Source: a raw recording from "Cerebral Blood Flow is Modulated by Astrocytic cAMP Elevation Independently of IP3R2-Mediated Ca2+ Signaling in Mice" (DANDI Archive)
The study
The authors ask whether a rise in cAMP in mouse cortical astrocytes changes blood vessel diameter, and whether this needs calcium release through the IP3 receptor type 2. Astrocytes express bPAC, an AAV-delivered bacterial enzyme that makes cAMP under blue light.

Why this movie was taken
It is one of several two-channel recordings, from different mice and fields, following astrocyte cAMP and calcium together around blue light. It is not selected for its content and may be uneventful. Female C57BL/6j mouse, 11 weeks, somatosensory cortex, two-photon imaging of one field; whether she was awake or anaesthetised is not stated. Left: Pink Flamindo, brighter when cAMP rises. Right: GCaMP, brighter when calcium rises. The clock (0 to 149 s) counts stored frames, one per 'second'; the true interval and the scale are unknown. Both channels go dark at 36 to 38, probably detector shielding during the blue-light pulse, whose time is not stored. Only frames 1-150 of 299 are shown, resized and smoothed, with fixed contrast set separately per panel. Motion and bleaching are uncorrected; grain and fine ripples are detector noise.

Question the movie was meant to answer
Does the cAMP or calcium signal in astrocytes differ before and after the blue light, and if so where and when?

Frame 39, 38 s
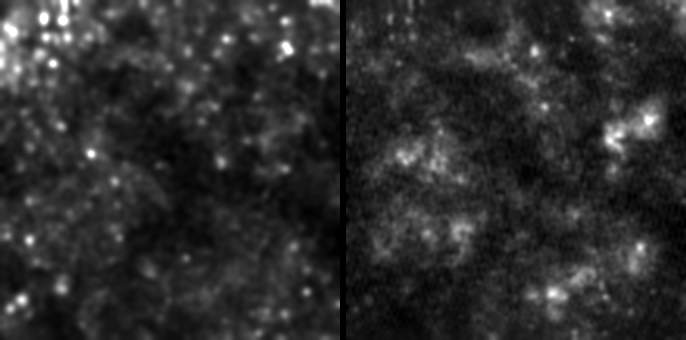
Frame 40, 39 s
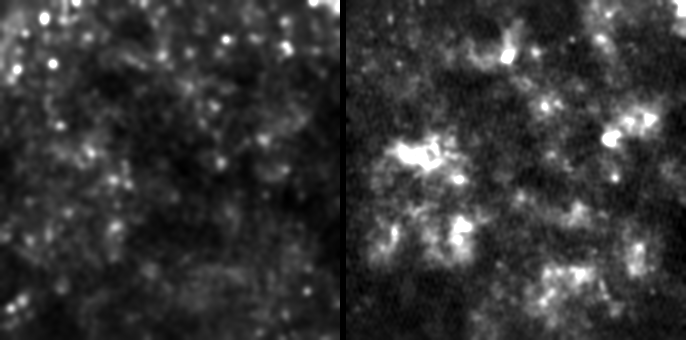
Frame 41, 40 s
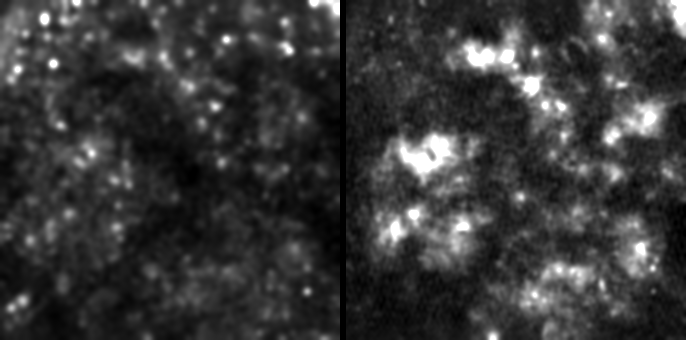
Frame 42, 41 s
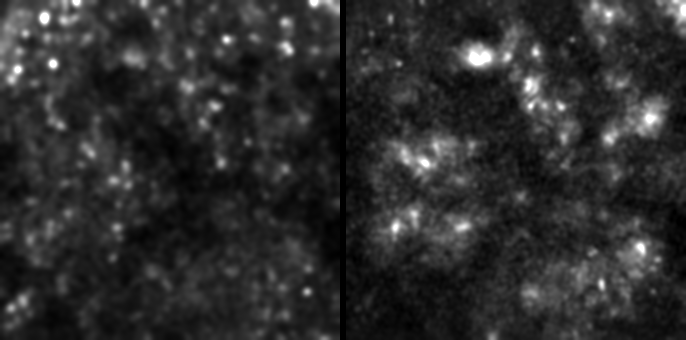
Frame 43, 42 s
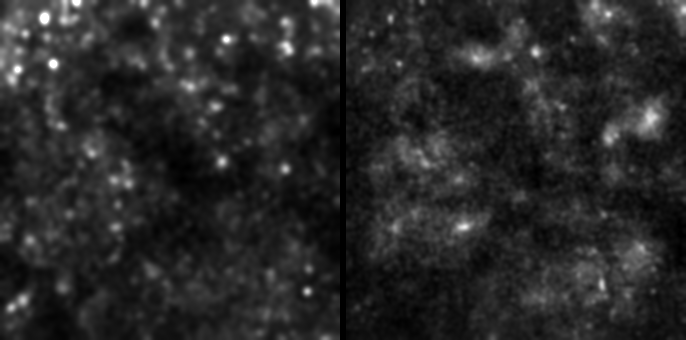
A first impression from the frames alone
Brief multi-territory calcium event right after the dark frames, with staggered peaks. Frames: the right-edge and lower-edge patches are already bright at 38 s. The clump and most territories are strong at 39 to 40 s. The upper cluster and its string peak at 40 s, and the upper cluster is still saturated at 41 s while others fall. Nearly all is gone by 42 s, and no front crosses the gaps between territories. Inference: a near-synchronous trigger acts on cells with different delays, or subthreshold spread occurs out of plane. The onset may be hidden in the dark frames. The later rises after tissue shifts are several-fold weaker, so light may add to arousal, either through bPAC or by startling the mouse. The large tissue shift at 38 s is the main confound.

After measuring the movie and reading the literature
Astrocyte calcium surge follows the presumed light pulse
In all five recordings opened, astrocyte patches across the view brighten together for about three frames soon after the presumed blue-light pulse, but in two recordings of one field the surge came at different delays and the order of patches matched only weakly; what causes the surge was not tested.

The controls that would settle the cause (bPAC-negative, opsin-free or IP3R2-knockout mice, pupil or movement tracking) are not among the movies, so the mechanism is untested.

What is seen is clear. After the two dark frames, 28 of 28 territories in the main movie brighten in GCaMP and the panel reaches 2.14 and 2.31 times baseline at 39 and 40 (baseline SD 0.018). It is mostly over by 42. The same kind of surge follows the dark frames in 5 of 5 two-photon movies, covering three fields. Smoothing and contrast could not make it.

The stagger is real but spans under one frame, reliably measured within the event (split-half rho 0.96). Frame 38 needs correction: it largely shows another tissue plane, seen again without light at 127. The right patch is no brighter at 38 than at 127, so its early onset is unsupported; lower clump and lower edge keep some excess.

Movie _341 is the same field, which allows the reader's own test. There the surge peaks seven frames after the dark frames instead of three, and territory order agrees weakly: rho 0.27 (n=26, CI -0.19 to 0.63), up to 0.39 in a narrow window. A second field pair gives 0.007 (n=40). A simulation with order forced to repeat gives 0.84-0.99, so strictly fixed delays are not supported in 2 of 2 pairs. It omits the shifted frame 38 and clipping. A partial tendency for the upper cluster and string to be late (2 of 2 recordings) remains possible.

Variable latency in the same cells favours a response of the animal over a fixed cellular one. I infer arousal or startle, about 0.55. Two of three large light-free tissue shifts in the main movie were followed by clear smaller calcium rises and one was marginal. Evidence against: in _341 movement coincides with calcium rather than clearly preceding it; calcium there was slightly raised before the pulse; smaller shifts gave no rise; and movement could not be measured in three movies. Variable calcium on repeated stimulation is also reported for light-driven receptors in culture (PMC4169180), so bPAC is not excluded. Red cannot decide: it follows green in all five movies, also without light, as bleed-through would.

The nearest paper opened, PMC6981284, shows startle-evoked astrocyte calcium without detectable cAMP; PMC10487464 shows awake opsin-free mice reacting to cortical light. What is left is a two-pulse comparison in one field. The source paper was not readable. The surge is real and of a known kind; it warns that post-light calcium here may carry sensory and motion effects.

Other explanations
A. bPAC/cAMP raises calcium directly in each cell (about 0.2 as main driver; about 0.35 as a contributor). For: tight timing in 4/5 movies; light-driven Gs signalling raises calcium in cultured astrocytes, with responses highly variable on repetition (PMC4169180), so variable latency and order do not by themselves refute it. Main red stays 8-10% up until about 70, as a real cAMP rise might. Against: latency 3 vs 7 frames in one field; fixed order not seen; _341 red only 0-2% up at 44-70; main's red plateau coincides with reduced image match (0.82-0.88). Fast red is not usable: red follows green in all 5 movies at slopes 0.14-0.21 in the event and 0.07-0.21 in light-free frames (r 0.10-0.41 there), consistent with bleed-through, not proof of it. PF being insensitive to a small cAMP rise is not excluded.
B. Focal shift or movement alone: <0.05 for 39-41; about 0.6 for 38 (lower patches retain +0.28 to +0.36, others near zero).
C. Detector rebound: <0.02. Patch-specific and, in _341, absent at 38 (1.00).
D. Opsin-independent direct light or heat effect on tissue: about 0.12. Not testable here; variable latency is against.
E. Wave from a point source: about 0.03. No front seen; time vs y rho -0.25 to -0.39, vs x 0.19-0.23, so a weak gradient remains.
F. Coincidence of spontaneous events: about 0.03. No light-free rise in any of the five shown excerpts matched the post-dark peak of its movie.

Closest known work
Nearest: PMC6981284 (opened). Same: GCaMP and Pink Flamindo in mouse cortical astrocytes; abrupt stimulus gives large calcium and no detectable cAMP; brief LC axon stimulation gives prazosin-sensitive calcium. Differs: no bPAC. Left as new: only a small comparison of latency and patch order between two pulses on one field.
PMC10487464 (opened). Same: awake cortical blue light acts without the opsin. Differs: the control readout is arteriole diameter, not astrocyte calcium.
PMC9352348 (opened). Same: startle and locomotion activate nearly all astrocytes in a field. Differs: no optogenetics.
PMC4169180 (opened). Same: Gs/cAMP-linked light tool raises astrocyte calcium, variable on repetition. Differs: culture, not bPAC.
PMC5544736 (opened): bPAC with Pink Flamindo in HeLa cells; in vivo only drug-evoked astrocyte cAMP.
PMC12554215 (opened): astrocyte DdPAC plasticity persists without IP3R2; no surge timing in passages read.
PMC10089924, PMC11002016, PMC387267: search summary only, not opened.

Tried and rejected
Processing as the source: the display resizing, smoothing and fixed contrast cannot create a threefold, patch-specific, multi-frame rise, and clipping only understates it. Temporal averaging or the unknown interval limits delays to fractions of a frame and could blur true order; the forced-order simulation says sampling phase and noise alone would leave rho 0.84 or more. Excerpt: only the first 150 frames of each file, one dark period each; the dark frames hide onset and the pulse time is not stored.
Rigid registration: in-plane shift after the pulse only 0.4-0.8 px, so the change is out of plane or non-rigid. Duplicate frames: none in main. Raster timing: x vs time rho only 0.19-0.23. Fast red rise as cAMP: not separable from green bleed-through. Frame interval from half-dark frames: slopes 0.14-0.21, clipped, no seconds obtained. Movement index in _345, _348, _351: baseline match too low.

